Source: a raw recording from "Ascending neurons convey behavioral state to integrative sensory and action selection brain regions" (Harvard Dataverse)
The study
A screen of Drosophila ascending neurons, which project from the ventral nerve cord to the brain. Axons were imaged by two-photon microscopy while tethered flies behaved on a ball, spontaneously or after CO2 puffs.

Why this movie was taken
One of 50 driver-line videos, each line labelling different neurons, collected to relate axon signals to behaviour. Adult female, SS42749 split-Gal4 driving OpGCaMP6f (cyan, calcium) and tdTomato (red, activity-independent); whitish where both are bright. Top: side camera, fly facing right, scale unknown. Bottom: simultaneous cross-section of axons in the neck connective, about 0.13 µm/pixel horizontally, vertical scale unknown. White outlines and magenta numbers (0, 1) are burned-in ROI marks. 30 frames/s, 0-9.97 s; the two-photon image updates only about 4.3 times/s. CO2 puff from a needle in front of the fly at about 1.8-2.5 s (±0.2 s); an earlier puff ended about 9 s before the start. This is a shrunk, compressed excerpt (seconds 40-50 of 150 s), window picked automatically from the fluorescence traces; speckle is noise, not dF/F, and can mask small calcium changes. Black or warped margins are probably padding or motion correction.

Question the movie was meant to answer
Does the fluorescence of these axons change with the fly's behaviour or the puff, and if so when?

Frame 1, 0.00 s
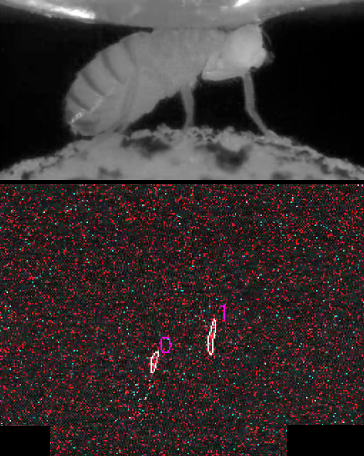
Ascending neurons carry information from the fly's ventral nerve cord, which holds the circuits moving legs and abdomen, up through the neck connective to the brain. Such signals can tell the brain what the body is doing, for instance walking, resting or grooming. The two outlined axons, probably a left-right pair of one cell type, are cut across in the neck. When an axon fires, calcium enters through voltage-gated channels and OpGCaMP6f brightens within a fraction of a second, then fades more slowly as calcium is cleared. tdTomato ignores calcium, so it separates real activity from an axon shifting as the neck moves. The CO2 puff due at about 1.8 s will test whether these cells follow the odour or air stimulus itself, or the action it provokes.

For now the fly seems to be standing, its visible fore- and midleg planted on the ball and its abdomen tip lowered close to the surface, though one frame cannot prove stillness. Neither axon stands out in OpGCaMP6f from the detector noise, which fits low calcium and little firing but could hide weak activity. A sparse cluster of OpGCaMP6f signal beside axon 0, outside its outline, may be another neurite, a displaced axon, or noise.

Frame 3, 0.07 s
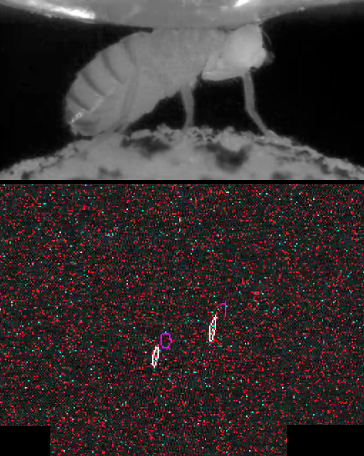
The fly holds its standing posture, with no visible change in its legs, abdomen or head, and neither axon shows a convincing rise in OpGCaMP6f above the noise. This fits axons that are quiet or only weakly active while the fly stands, before the puff, though 0.07 s is too brief to establish a resting level.

The two-photon image has refreshed, and both outlines are shorter and shifted slightly in the same direction. Small tissue movement in the neck or redrawing around noisy tdTomato could explain this, and it is not evidence of firing. The OpGCaMP6f cluster beside axon 0 has not persisted, so the earlier note's noise reading now looks more likely than a second neurite, although a brief signal cannot be excluded.

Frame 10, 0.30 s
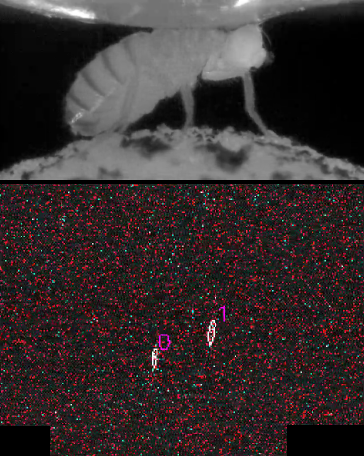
The system has not visibly changed: the fly keeps its standing posture, with foreleg and midleg planted and the abdomen tip still low, and neither axon brightens in OpGCaMP6f beyond the scattered noise. About 0.3 s of unbroken stance now makes standing a firmer reading than one frame allowed. With no step or abdominal movement visible, these cells have no obvious action to report, so low firing is the simplest explanation, though weak tonic activity could be hidden.

The single two-photon refresh in this interval moves both outlines slightly in the same direction, which probably reflects a small shift of the neck tissue or redrawn outlines. A shared shift without a matching OpGCaMP6f rise is not a sign of calcium entry. This still precedes the puff, so it adds to the quiet baseline against which a response can be judged.

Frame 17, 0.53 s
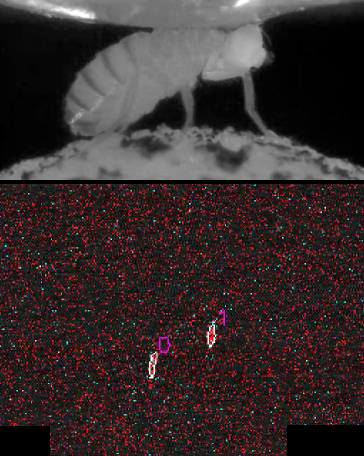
Both axons still look quiet while the fly stands, and this refresh gives better evidence for that than the earlier ones. Axon 1 now shows tdTomato filling much of its outline, with no matching rise in OpGCaMP6f. Because tdTomato does not respond to calcium, its brightening is not a sign of firing. Either the axon has moved slightly into better focus or chance photon noise has made it more visible. If it is focus, the axon was in the imaging plane and still gave little OpGCaMP6f signal, so low calcium is a better explanation than an axon missing from view. Axon 0 shows only a weak hint of tdTomato, so its silence is less certain.

The legs stay planted and the abdomen tip stays low, so the fly is not visibly moving. The small shift of both outlines probably reflects neck tissue moving or the outlines being redrawn. The puff is still more than a second away.

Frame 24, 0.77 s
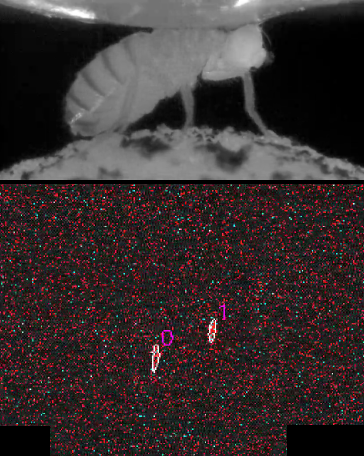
The system has not visibly changed: the fly keeps standing, with its legs planted and abdomen tip low, and neither axon brightens in OpGCaMP6f. What improves is the evidence for axon 0, which now shows tdTomato along much of its outline, while axon 1 keeps some of its own. With both axons probably in the imaging plane, their lack of OpGCaMP6f signal is better explained by low calcium than by axons lost from view, although sparse firing could still sit below the noise.

In the single refresh of this interval, both outlines shift the same way, axon 0 slightly more than axon 1. The neck tissue may be sliding or deforming a little, perhaps from internal movements that the side camera cannot see, or the outlines may simply be refitted to noisy signal. The puff is still about a second away, so this extends the resting baseline.

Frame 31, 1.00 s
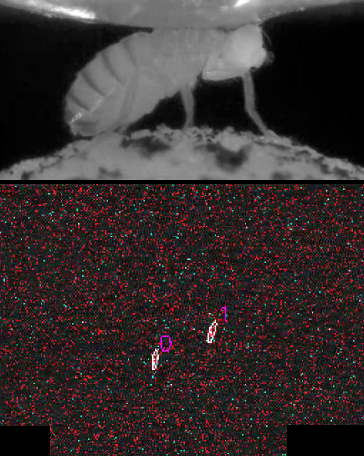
The system has not visibly changed: the fly stands with its legs planted and its abdomen tip low, and neither axon shows an OpGCaMP6f rise that stands out from the noise. A full second of unbroken stance without a calcium signal fits ascending neurons that fire little while there is no movement to report, although weak tonic firing could still be hidden.

In the one refresh of this interval, axon 0's outline shortens, and a few OpGCaMP6f specks lie just beyond its shortened end, where the longer outline reached before. They could come from a part of the axon now left outside the outline, but specks as bright are scattered elsewhere, so noise is the simpler reading unless they persist. Both axons also show less tdTomato than before, which means a poorer view of them, through focus or photon noise, and makes this frame weaker evidence of silence than the last.

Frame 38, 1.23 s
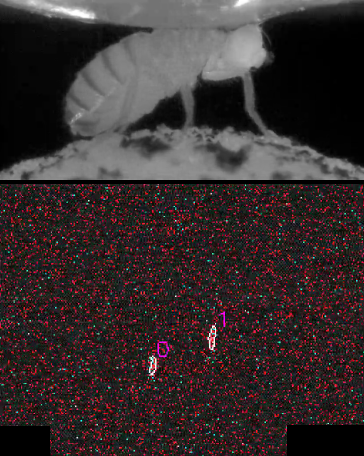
The system has not visibly changed: the fly stands with its legs planted and abdomen tip low, and neither axon shows an OpGCaMP6f rise. Axon 1 contains tdTomato along with only one or two OpGCaMP6f specks, no more than the surrounding noise. Axon 0 also keeps some tdTomato. Both axons are therefore probably still in view with low calcium, although weak firing could be hidden.

The OpGCaMP6f specks just beyond axon 0's end have not persisted, even though its outline has now moved over roughly that place, which favours the earlier noise reading over a missed piece of active axon. In the single refresh, both outlines shift together by a similar amount, and the gap between them widens slightly. The neck tissue may be sliding and deforming a little while the legs stay still, or the outlines may have been refitted to noise. The puff is still about half a second away.

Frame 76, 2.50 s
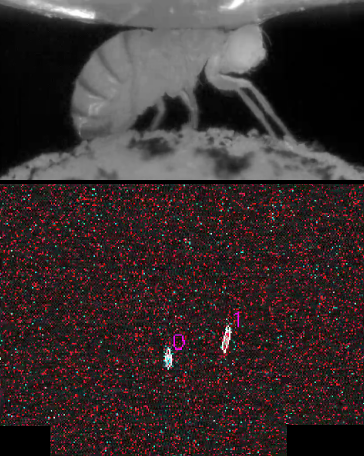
Axon 0 gives the first convincing sign of activity, just after the fly reacts within the expected puff window. The fly stands until about 1.9 s, when its legs start to move. The ball's surface then rolls toward the head by nearly a tenth of a body length until about 2.1 s and rolls back by about 2.3 s, while both forelegs brace ahead, another leg shows behind the midleg, and the abdomen curves more steeply with its tip still low. This looks like a brief backward shove and release rather than walking, probably provoked by the CO2 or air. In another ascending type, the dorsal moonwalker neurons, activity accompanies flies pushing down on the ball with all six legs, which also rotates it back and forth (PMC6197219); whether these cells behave alike is a guess.

OpGCaMP6f shows only a hint at axon 0 in the image first shown at 2.17 s, then fills it in the one first shown at 2.40 s. Both outlines move together, probably as posture shifts the neck, but movement alone should not favour OpGCaMP6f over tdTomato, so calcium entry is likelier. Axon 1 keeps mainly tdTomato, with at most a slight OpGCaMP6f rise, so the pair may respond unequally or axon 1's response may still be near the noise. The signal appears after the movement begins, but slow imaging and indicator delay cannot separate puff from action.

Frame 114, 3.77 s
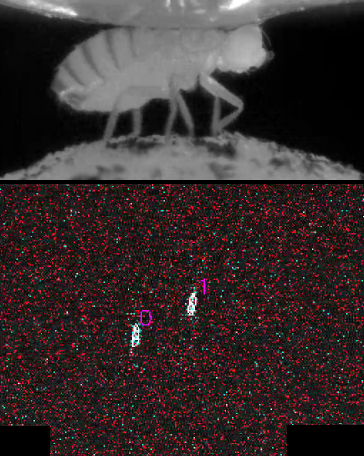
The fly moves from bracing into a raised stance, and calcium builds up in both axons. From about 2.7 s its legs reposition and the forelegs come back under the body, while the ball's surface again rolls toward the head and partly back. By 3.33 s the abdomen has lifted off the ball and is straightening, and by 3.77 s a second hindleg shows. Motor circuits in the nerve cord are probably reconfiguring leg and abdominal posture together.

Axon 0's OpGCaMP6f weakens somewhat in the images of 2.63 and 2.87 s but stays above its pre-puff level, then is strong by 3.33 to 3.57 s. The signal first seen at 2.40 s was therefore the start of a sustained rise, not an isolated flash. Axon 1 climbs too, detectably from 2.63 s and clearly by 3.57 s, so the pair differs more in strength or detection than in kind. Both axons shift far together as the posture changes, probably because the neck tissue is pulled, and a focus change may contribute. OpGCaMP6f outlasting the expected puff favours a link to movement or posture, although lingering CO2, arousal and slow calcium clearance remain possible.

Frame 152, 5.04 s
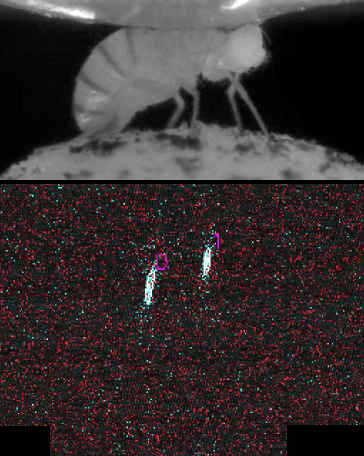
Both axons reach a high calcium plateau as the fly gives up its raised stance and pushes its rear down. A foreleg reaches forward at 3.97 s, and by 4.20 s the abdomen has curled back to the ball, whose surface slips rearward under the fly, suggesting one short forward step or push. The ball then only jitters until about 4.8 s, when it starts a slow rearward creep. At 4.60 s what is probably a hindleg extends behind the abdomen, then by 4.83 s lies back along the ball as the fly holds a forward-braced posture.

OpGCaMP6f dips at 3.80 s, when both axons look briefly short, then climbs: axon 0 is near its plateau by about 4.3 s and axon 1 by about 4.5 s, with no clear rise after that. Axon 0 looks largest at the end mainly because its outline is longer, which may be better focus rather than more firing. OpGCaMP6f dominating tdTomato still favours calcium. The abdomen was also low before the puff while the axons were quiet, so abdominal position alone does not explain the activity. Forceful leg or abdominal effort could, as could lasting arousal; slow indicator decay alone should not make the signal climb.

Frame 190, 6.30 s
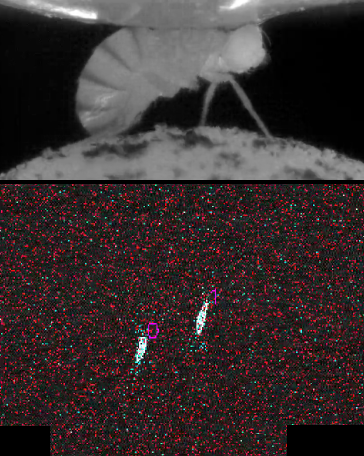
Both axons hold a high calcium load while the fly shifts from a slow push into a backward movement. Up to about 5.8 s the ball's surface creeps rearward and the planted legs are carried back with it, as if the fly were pushing forward. The ball then starts rolling toward the head, just before a hindleg swings high behind the abdomen at 5.87 s. By 6.10 s that leg has dropped lower and a foreleg lifts ahead of the head. The roll continues to 6.30 s, when the forelegs are spread and the abdomen tip is still pressed down, so the legs are now probably backing the fly up.

OpGCaMP6f stays bright in both axons through all of this, with no lasting rise or fall at the reversal. Both axons move far together at that moment, probably as effort pulls the neck tissue. The plateau suggests continued firing linked to sustained effort or arousal rather than to individual steps or walking direction, though slow calcium clearance could blur step-by-step bursts. The puff should have ended almost 4 s earlier, so a direct response to it is less likely.

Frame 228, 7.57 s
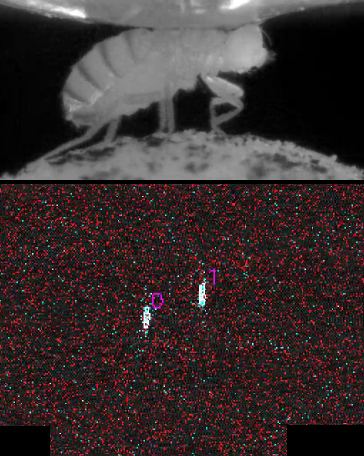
Both axons keep most of their calcium signal as the fly stops backing up and rises into a high stance. The ball's last roll toward the head ends around 6.50 s, as a foreleg reaches ahead of the head. The ball then creeps rearward by about a fifth of a body length until about 7.4 s, slowing as the forelegs fold back under the head. The abdomen lifts only after 7.14 s. By 7.37 s it is clear of the ball with the hindlegs braced behind, and by 7.57 s it has straightened further, much like the raised stance near 3.8 s.

OpGCaMP6f remains strong in axon 1, whereas axon 0 fades in the images of 6.37 and 6.60 s and is bright again at 6.83 s. Both axons shorten and shift jointly at 6.37 s, and calcium is unlikely to clear and refill so fast, so axon 0 probably slipped partly out of focus as neck tissue moved during the reach. The signal persists at least 0.3 s after the abdomen lifts, so abdominal pressing may not be needed to maintain it. The hindlegs still brace, however, and calcium left from earlier firing could bridge that time. Lasting arousal or the effort of holding posture fits, but neither is shown.

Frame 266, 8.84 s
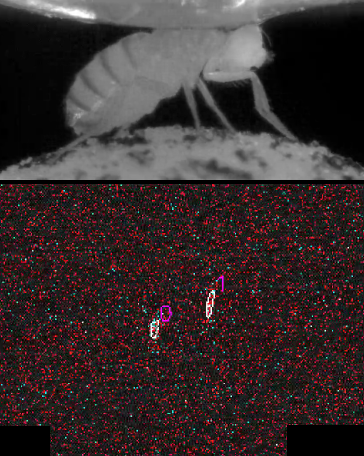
Both axons lose most of their calcium signal as the fly leaves its raised stance, makes one large forward step and settles into a still, forward-braced posture. From about 7.6 s the rear sinks and the ball jerks toward the head, and from 7.70 s the forelegs reach ahead. Between 8.00 and 8.20 s several legs step in quick succession and the ball's surface rolls rearward by more than half a body length, faster than at any earlier time. A foreleg stays raised ahead of the head until about 8.3 s, and from 8.40 s the legs and ball barely move.

OpGCaMP6f weakens first in axon 0, at 7.77 s, then fades in both over several refreshes and nears its pre-puff level by about 8.5 s, while tdTomato remains visible. The axons are therefore probably still in view, and falling calcium explains the change better than lost focus, although both shift and tilt during the step.

The decline spans the strongest forward movement of the excerpt, so stepping alone does not sustain firing. A braced posture near 5 s accompanied strong signal, so holding that posture is not sufficient either. Firing probably dropped slightly earlier, as pushing effort or arousal waned, and the remaining calcium was then cleared.

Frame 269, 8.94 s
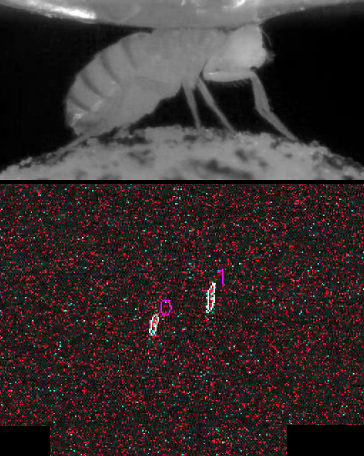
The system has not visibly changed: the fly holds its forward-braced posture with legs and ball still, and both axons stay low in OpGCaMP6f. In the single two-photon refresh, both axons still contain tdTomato, with only a few OpGCaMP6f specks among it. Both axons are probably still in view, so low calcium remains the best explanation, with most of the earlier load now cleared and little new firing to replace it.

Axon 0 carries slightly more OpGCaMP6f specks, here and in the previous image, than in its resting images before the puff. A little calcium may therefore remain in it, although the excess is close to the noise and weak firing could also be hidden. Both outlines shift slightly the same way without any leg movement, as they did before the puff, which fits small neck tissue motion or refitting. The axons now nearly resemble their pre-puff state, although the fly's forward-braced stance differs from its posture then.

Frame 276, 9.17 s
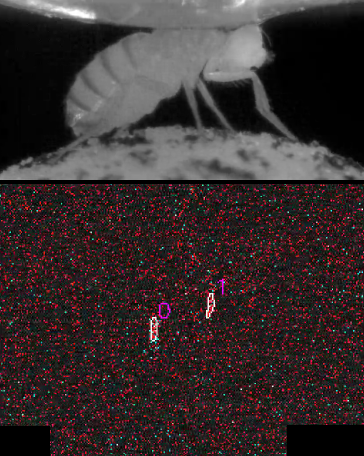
The system has not visibly changed: the fly holds its forward-braced posture with legs and ball still, and neither axon shows a convincing OpGCaMP6f rise. In the single two-photon refresh, tdTomato remains in both outlines, so the axons are probably still in view with low calcium. The stance has now lasted about three quarters of a second without the signal returning, further evidence that this posture alone does not drive the cells, although weak firing could be hidden.

A few OpGCaMP6f specks lie at and just beyond the end of axon 0, where part of the axon may lie outside the outline. Axon 0 has now shown slightly more specks than it did at rest in three successive images, while axon 1 has none to speak of here, so a little residual calcium in axon 0 is as good a reading as noise. Both outlines shift the same way, axon 1 more than axon 0, and axon 1's shortens, while the legs stay planted. Slight neck tissue movement or refitting explains this better than firing.

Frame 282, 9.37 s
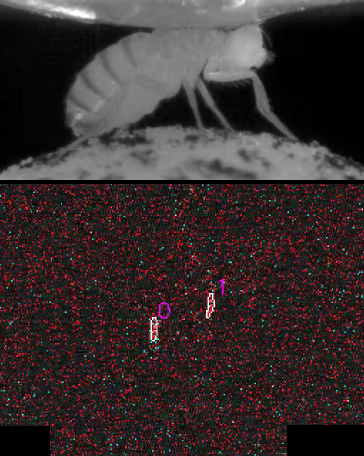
The system has not visibly changed: the fly holds its forward-braced posture, with its legs planted, its abdomen tip low and the ball still. It has now barely moved for almost a second, so this is probably a settled pause rather than a brief gap between steps, with the motor circuits in the nerve cord keeping a steady stance.

The axons cannot be judged afresh, because the two-photon image has not refreshed since 9.17 s. The low OpGCaMP6f in both axons is therefore the same measurement, not further evidence of silence, and the specks just beyond the end of axon 0 have not yet been tested for persistence. Only the behavioural side of the comparison gains here: no movement occurs that these axons could be reporting, but any firing during these 0.2 s would go unseen until the next refresh.

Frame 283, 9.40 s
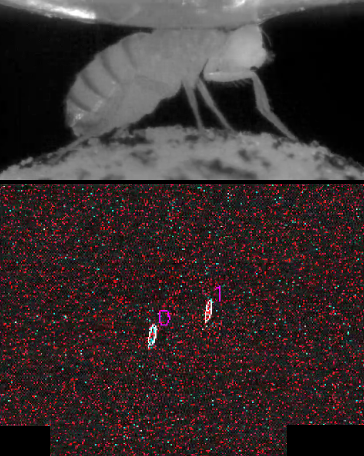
The fly still holds its braced posture with legs and ball still, while axon 0 gives a weak hint of calcium. The two-photon image has now refreshed, and axon 0 contains several OpGCaMP6f specks among its tdTomato, whereas axon 1 holds almost only tdTomato. The signal is far below that of the active period, so leftover calcium, a little firing in axon 0 or chance noise could each explain it, and one refresh cannot decide. If it is real firing, no visible movement accompanies it.

Both outlines shift the same way, and axon 0's now reaches over part of the place where the specks lay just beyond its end. That patch does not stand out beyond the new outline, so those specks were either noise or a piece of axon 0 that the earlier outline missed. With the legs planted, the shift probably reflects small neck tissue movement or refitting.

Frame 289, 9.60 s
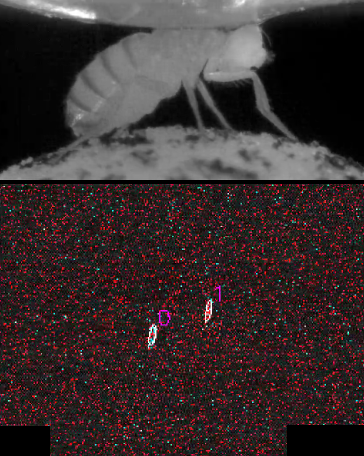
The system has not visibly changed: the fly holds its forward-braced posture with legs planted, abdomen tip low and ball still, now for about 1.2 s. The nerve cord's motor circuits are probably maintaining steady muscle tone rather than preparing a step, although the side camera would miss small changes in muscle force.

The two-photon image has not refreshed since 9.40 s, so the weak OpGCaMP6f hint in axon 0 and its near absence in axon 1 are the same measurement, and their persistence says nothing about continued firing. Whether axon 0 holds leftover calcium, fires a little or shows only noise is still undecided. The continued stillness adds one thing: if axon 0 did fire near 9.40 s, no visible movement has followed within 0.2 s, so that firing was not an early sign of an action starting in this interval.

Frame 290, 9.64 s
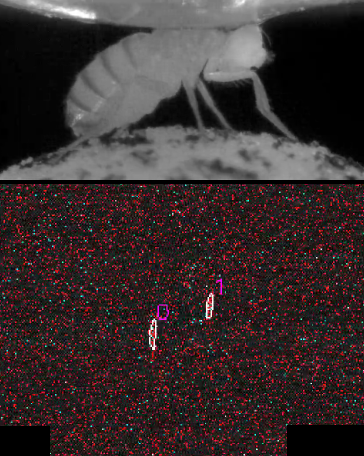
The system has not visibly changed: the fly keeps its forward-braced posture with legs and ball still, and axon 0's weak hint of calcium has not lasted. In the refreshed two-photon image, axon 0 contains mainly tdTomato with few OpGCaMP6f specks, and axon 1 likewise. Both axons are therefore probably still in view with low calcium. Axon 0 had carried slightly more specks than at rest in each image from 8.70 to 9.40 s, so the last of its earlier calcium may now have run down. Chance noise or a very brief bout of firing could equally explain why 9.40 s stood highest.

Both outlines shift the same way, and axon 0's lengthens, although the legs stay planted. A short streak of tdTomato continues beyond its end with almost no OpGCaMP6f. It may be a piece of axon 0 left outside the outline, so small neck tissue movement or imperfect refitting fits better than a change in activity.

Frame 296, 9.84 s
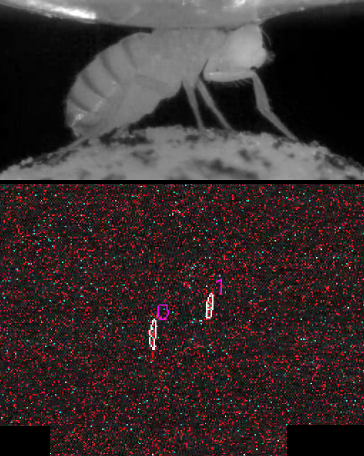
The system has not visibly changed: the fly holds its forward-braced posture with legs planted, abdomen tip low and ball still, now for about 1.4 s. Such a long pause after the earlier pushing, backing and stepping suggests that the bout of action that began around the puff has ended, at least for now, with the nerve cord's motor circuits probably just supporting the body.

The two-photon image has not refreshed since 9.64 s, so the low OpGCaMP6f in both axons is the same measurement and adds no new evidence of silence. The short streak of tdTomato beyond axon 0's end is likewise untested. The stillness does extend the check on the weak hint at 9.40 s: no visible movement has followed it for over 0.4 s, so if axon 0 did fire then, it did not herald an action on this timescale. This fits noise or leftover calcium but cannot prove either.

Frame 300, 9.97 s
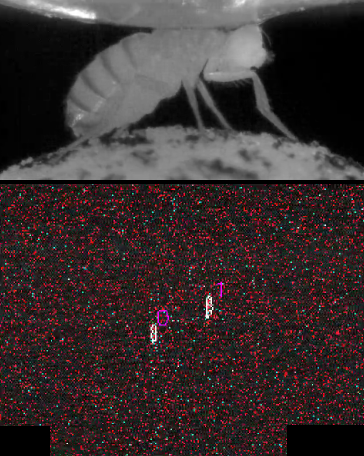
The system has not visibly changed: the fly holds its forward-braced posture with legs and ball still, now for about 1.5 s, and both axons stay low in OpGCaMP6f. In the single two-photon refresh, tdTomato remains inside both outlines with almost no OpGCaMP6f, so the axons are probably still in view with low calcium, and the 9.40 s hint has again failed to return. Axon 0's outline shortens and the tdTomato streak beyond its end is gone, so that streak was probably noise or a briefly visible piece of axon. A few OpGCaMP6f specks there now are no stronger than noise.

Over the whole excerpt, calcium rose from around the puff and the first shove, stayed high through pushing, backing and raised standing, and fell through one large forward step into the final pause. This fits signalling of a lasting active, effortful or aroused state better than of single steps, but one puff cannot separate stimulus, arousal and effort.

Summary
Ascending neurons carry information about the body from the fly's nerve cord to its brain. Firing admits calcium, which brightens OpGCaMP6f; tdTomato helps show whether an axon is still in view. Until about 1.9 s the fly stood still and both axons looked quiet. Within the expected puff window it braced its forelegs ahead and shoved the ball briefly toward its head and back (1.9-2.3 s). Calcium then rose in axon 0 from about 2.4 s and in axon 1 more weakly from about 2.6 s, was clear in both by 3.6 s as the fly rose, and reached a plateau by about 4.5 s. It stayed high through slow pushing, a backward movement from 5.8 to 6.5 s and another raised stance near 7.5 s, apart from a brief dip in axon 0 near 6.5 s that was probably focus. It fell from 7.77 s and neared the resting level by about 8.5 s, while the fly made one large forward step (8.0-8.2 s) and then held still. The axons probably signal a lasting active or effortful state, with motor circuits or sensory feedback driving them, but the movie does not show their inputs.

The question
Partly. Both axons' fluorescence changes with behaviour: low while the fly stands (0-1.9 s), rising from about 2.4 s, high from about 3.3 to 7.6 s during posture changes, pushing and backing, and low in the final pause (about 8.5-9.97 s). The 1.00, 6.30 and 9.97 s frames show the contrast. tdTomato remaining at rest argues against simple loss of focus. The first clear rise, at about 2.4 s, follows the first movement by roughly half a second, and strong signal long outlasts the expected puff, so a simple stimulus response is unlikely. However, one puff, slow imaging and indicator delay leave stimulus, arousal and effort entangled. Noise could also hide weak activity.

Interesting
1. Calcium stays high when the fly changes from pushing to backing (about 5.8 s), yet falls across the largest forward step (8.0-8.2 s). The axons may report pushing effort or arousal rather than stepping or direction. Another ascending type, the dorsal moonwalker neurons, is active when flies push down on the ball (PMC6197219), but these may be different cells. Low to moderate confidence, because slow clearance blurs bursts. Measuring leg force on the ball across many spontaneous and puff-evoked bouts could test this.

2. Axon 0 brightens slightly before axon 1 (2.40 against 2.63 s) and weakens first (7.77 s). The two sides may receive different input, perhaps from legs on opposite sides, but axon 1's early rise may simply sit closer to the noise, and axon 0 also dimmed briefly near 6.5 s without axon 1, probably through focus. Low confidence. Repeated bouts with cameras on both sides and tdTomato-normalised traces could test this.

3. Both axons shift together as posture changes, and at 9.97 s they still lie away from their pre-puff position, although the head is back where it was. Internal tissue may be pushed by leg effort or abdominal pressure. Moderate confidence that tissue moved, low for the cause; drift or image registration could contribute. Tracking tdTomato in volumes while monitoring the abdomen and legs could test this.

